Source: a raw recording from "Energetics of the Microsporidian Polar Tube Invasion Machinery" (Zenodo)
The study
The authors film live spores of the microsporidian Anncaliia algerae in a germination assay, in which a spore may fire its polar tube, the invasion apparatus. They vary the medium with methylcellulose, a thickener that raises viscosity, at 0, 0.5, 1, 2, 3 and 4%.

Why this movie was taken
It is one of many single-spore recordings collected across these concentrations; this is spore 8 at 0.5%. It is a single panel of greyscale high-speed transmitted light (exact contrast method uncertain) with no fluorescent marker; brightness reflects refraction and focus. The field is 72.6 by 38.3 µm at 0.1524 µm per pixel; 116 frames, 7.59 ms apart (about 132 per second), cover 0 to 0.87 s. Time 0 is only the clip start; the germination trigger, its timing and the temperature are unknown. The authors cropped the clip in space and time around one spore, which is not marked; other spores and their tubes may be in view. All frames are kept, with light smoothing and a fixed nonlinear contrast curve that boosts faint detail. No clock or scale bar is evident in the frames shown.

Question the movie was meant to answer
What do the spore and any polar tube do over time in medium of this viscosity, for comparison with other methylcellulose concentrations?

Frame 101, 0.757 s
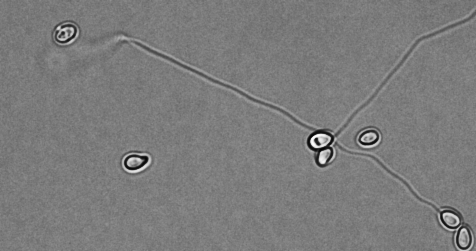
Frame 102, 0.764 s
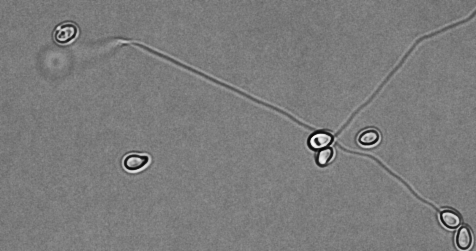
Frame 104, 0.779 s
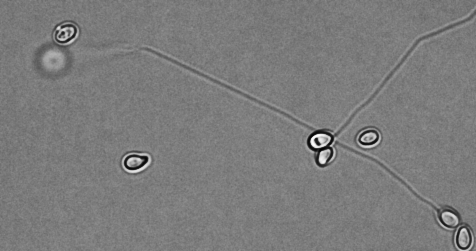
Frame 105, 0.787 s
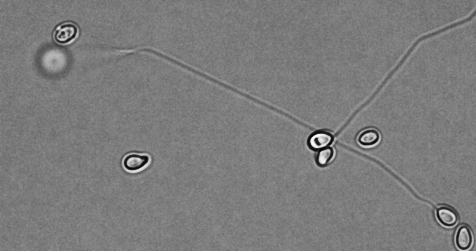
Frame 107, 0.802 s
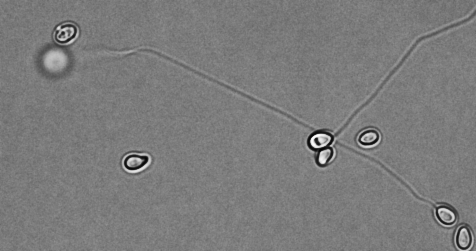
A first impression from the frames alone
Straightening starts in the distal tube and reaches the spore last, as if pull-back begins at the tip end. The frames show an order. The wavy stretch between the distal bend and the central pair straightens in one frame at 0.757 s. The bends near the spore flatten mostly by 0.779 s, and the spore itself jumps between 0.779 and 0.787 s. Rapid tube shortening after sporoplasm release is known in this species, but the background does not mention a distal-to-proximal sequence over about 30 ms. Inference: tension or shortening may be triggered at the opening tip and travel back toward the spore, slowed by viscous drag on the tube or by friction where it skirts the central pair. A pressure pulse starting in the spore should straighten the proximal tube first.

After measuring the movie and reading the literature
Parasite tube straightens unevenly as cargo emerges
As the parasite's cargo appeared at the far end of one fired tube, the far half of the tube pulled straight about 20 thousandths of a second before the half nearer the spore, but the one other recording that could test this showed uneven straightening with no tip-first order.

The test that would decide this first: a curvature record of unobstructed tubes, wholly in focus, through cargo release. None of the five other movies opened supplies it, and the one other tube that could be timed went against a tip-first rule.

When a microsporidian spore fires, its tube everts, stays extended while the sporoplasm travels down it, and then releases a round cargo at the far end. Here the tube lies in gentle waves, stable until about frame 99. Within one frame of the cargo disc first appearing (frame 101), the distal waves vanish.

In this one tube the order is real. Distal bends are half straightened at frame 100.4, a bend just before the central spore pair at 101.6, and bends between the pair and the spore at 102.4-103.1, a lag of 16-21 ms. The spore jumps 0.59 um between frames 104 and 105. A spent tube and neighbouring spores do not move, so drift did not produce it. Movement in depth cannot be seen in this projection. Near size-matched bends on the two sides of the pair differ by two frames.

A front travelling from tip to spore fits less well. On the spore side, bends nearest the spore straighten no later than those beside the pair. In thicker 1% medium, cargo appears at frame 185 and ripples are half gone between frames 188.4 and 190.8, with both the most distal stretch traced and the stretch nearest the spore late. Injected three-frame delays were recovered in four of six segments. The distal hook stays hooked meanwhile, and the spore detaches last. In a third, floating tube the spore is drawn in as cargo swells, without measurable local order. Of three movies without clear cargo release, two show no sudden change, and the third's is a refocus.

Seen, then, is uneven straightening close in time to cargo appearance, with the spore moving last, in two of two timed tubes; tip-first order in one of two. Not tested are cause and mechanism. My preferred account is that the tube shortens or tightens as cargo leaves and that contacts decide which part gives first. The central pair is nudged about 20 nm at this moment, but away from the tip, which does not favour simple dragging, and asynchrony in the 1% tube may not need contacts.

Loss of waviness at cargo emergence, shortening afterwards, and slightly asynchronous segments in E. hellem are in print (PMC7526891). The source paper, where searched, treats extension. What remains new is small: segment timing in two A. algerae tubes.

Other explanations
1. Tension or shortening begins at the opening tip and travels back, slowed by drag. For: distal-first order here, with tight intervals, and cargo timing. Against: not monotonic; in 1% medium half-times from tip side to spore are 189.98, 188.42, 190.80, 188.73, 188.70 and 190.63 frames, no tip-first trend, although the stretch next to the spore is among the latest; there the distal hook stays hooked while the main span straightens. About 12%.
2. Segments shorten at slightly different times for intrinsic reasons, as described for E. hellem. For: 1% spore 8 has uneven, unordered timing of similar size. Against: one tube cannot separate this from contacts. About 25%.
3. Uniform shortening, order set by bend size. Against: near size-matched bends differ by 2 frames; in frame 101 excess length falls by about 0.5 points in x225-305 and 0.2 in x342-385 (noisy). About 8%.
4. Focus, drift, tracing or projection. Drift and tracing are excluded by still neighbours and by traces lying on the tube. Movement in depth is invisible in projection, so part of the local order could come from it. About 5%.
The first reader's pressure-pulse argument is not a test: no pressure is measured, and pressure need not straighten the near end first (inference).

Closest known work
PMC7526891 (opened; same species) is nearest. Same: its Fig. 4a legend says that as cargo emerges 'the amplitude of the waveform is reduced, as has been previously noted[24]'; tubes shorten after cargo release (A. algerae 3%, E. hellem 24%), with E. hellem shortening distributed along the tube; the S6 legend says E. hellem segments 'appear to contract at slightly different times'. Left as new: a frame-by-frame timing of segments in two A. algerae tubes (tip-first in one, unordered in the other), and a spore that holds and then slips.
Its ref. 24, the earlier A. algerae report, was not available here, so the order may be described there.
PMC10931468 (opened): in V. necatrix the tube shortens after cargo emergence and the wall is proposed to stretch during passage and contract afterwards; no order along the tube in passages read.
PMC10942582 (opened): source paper, extension kinetics in passages read.
PMC10381864 (opened): review; notes elastic PTP1, nothing on order in passages read.
PMC10865828 (not opened): polaroplast transport into the sporoplasm membrane, by abstract.

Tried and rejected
The first proximal trace jumped onto a bystander spore and was redone in a narrower corridor. Excess-length percentages are noisy (some negative) and only a rough guide. Tube dimming as a second clock is confounded by focus. In 1% spore 8 my first reading, that ripples fade together, was too strong: with the sag removed by a cubic fit, half-times spread over 188.4-190.8 frames without order. An injected three-frame delay was recovered in 4 of 6 segments there (shifts of 2.9-3.0 frames) and ran off the clip window in 2, so a lag like the main one would have been seen in those 4. Some of those ripple traces are noisy (r falls back to 0.37-0.40 at single frames). In 0.5% spore 3 the tube floats and is out of focus near the spore, so local timing was not measured. Not possible here: true contour length, tip motion, and an unobstructed control in the same medium with cargo release and the whole tube in focus.

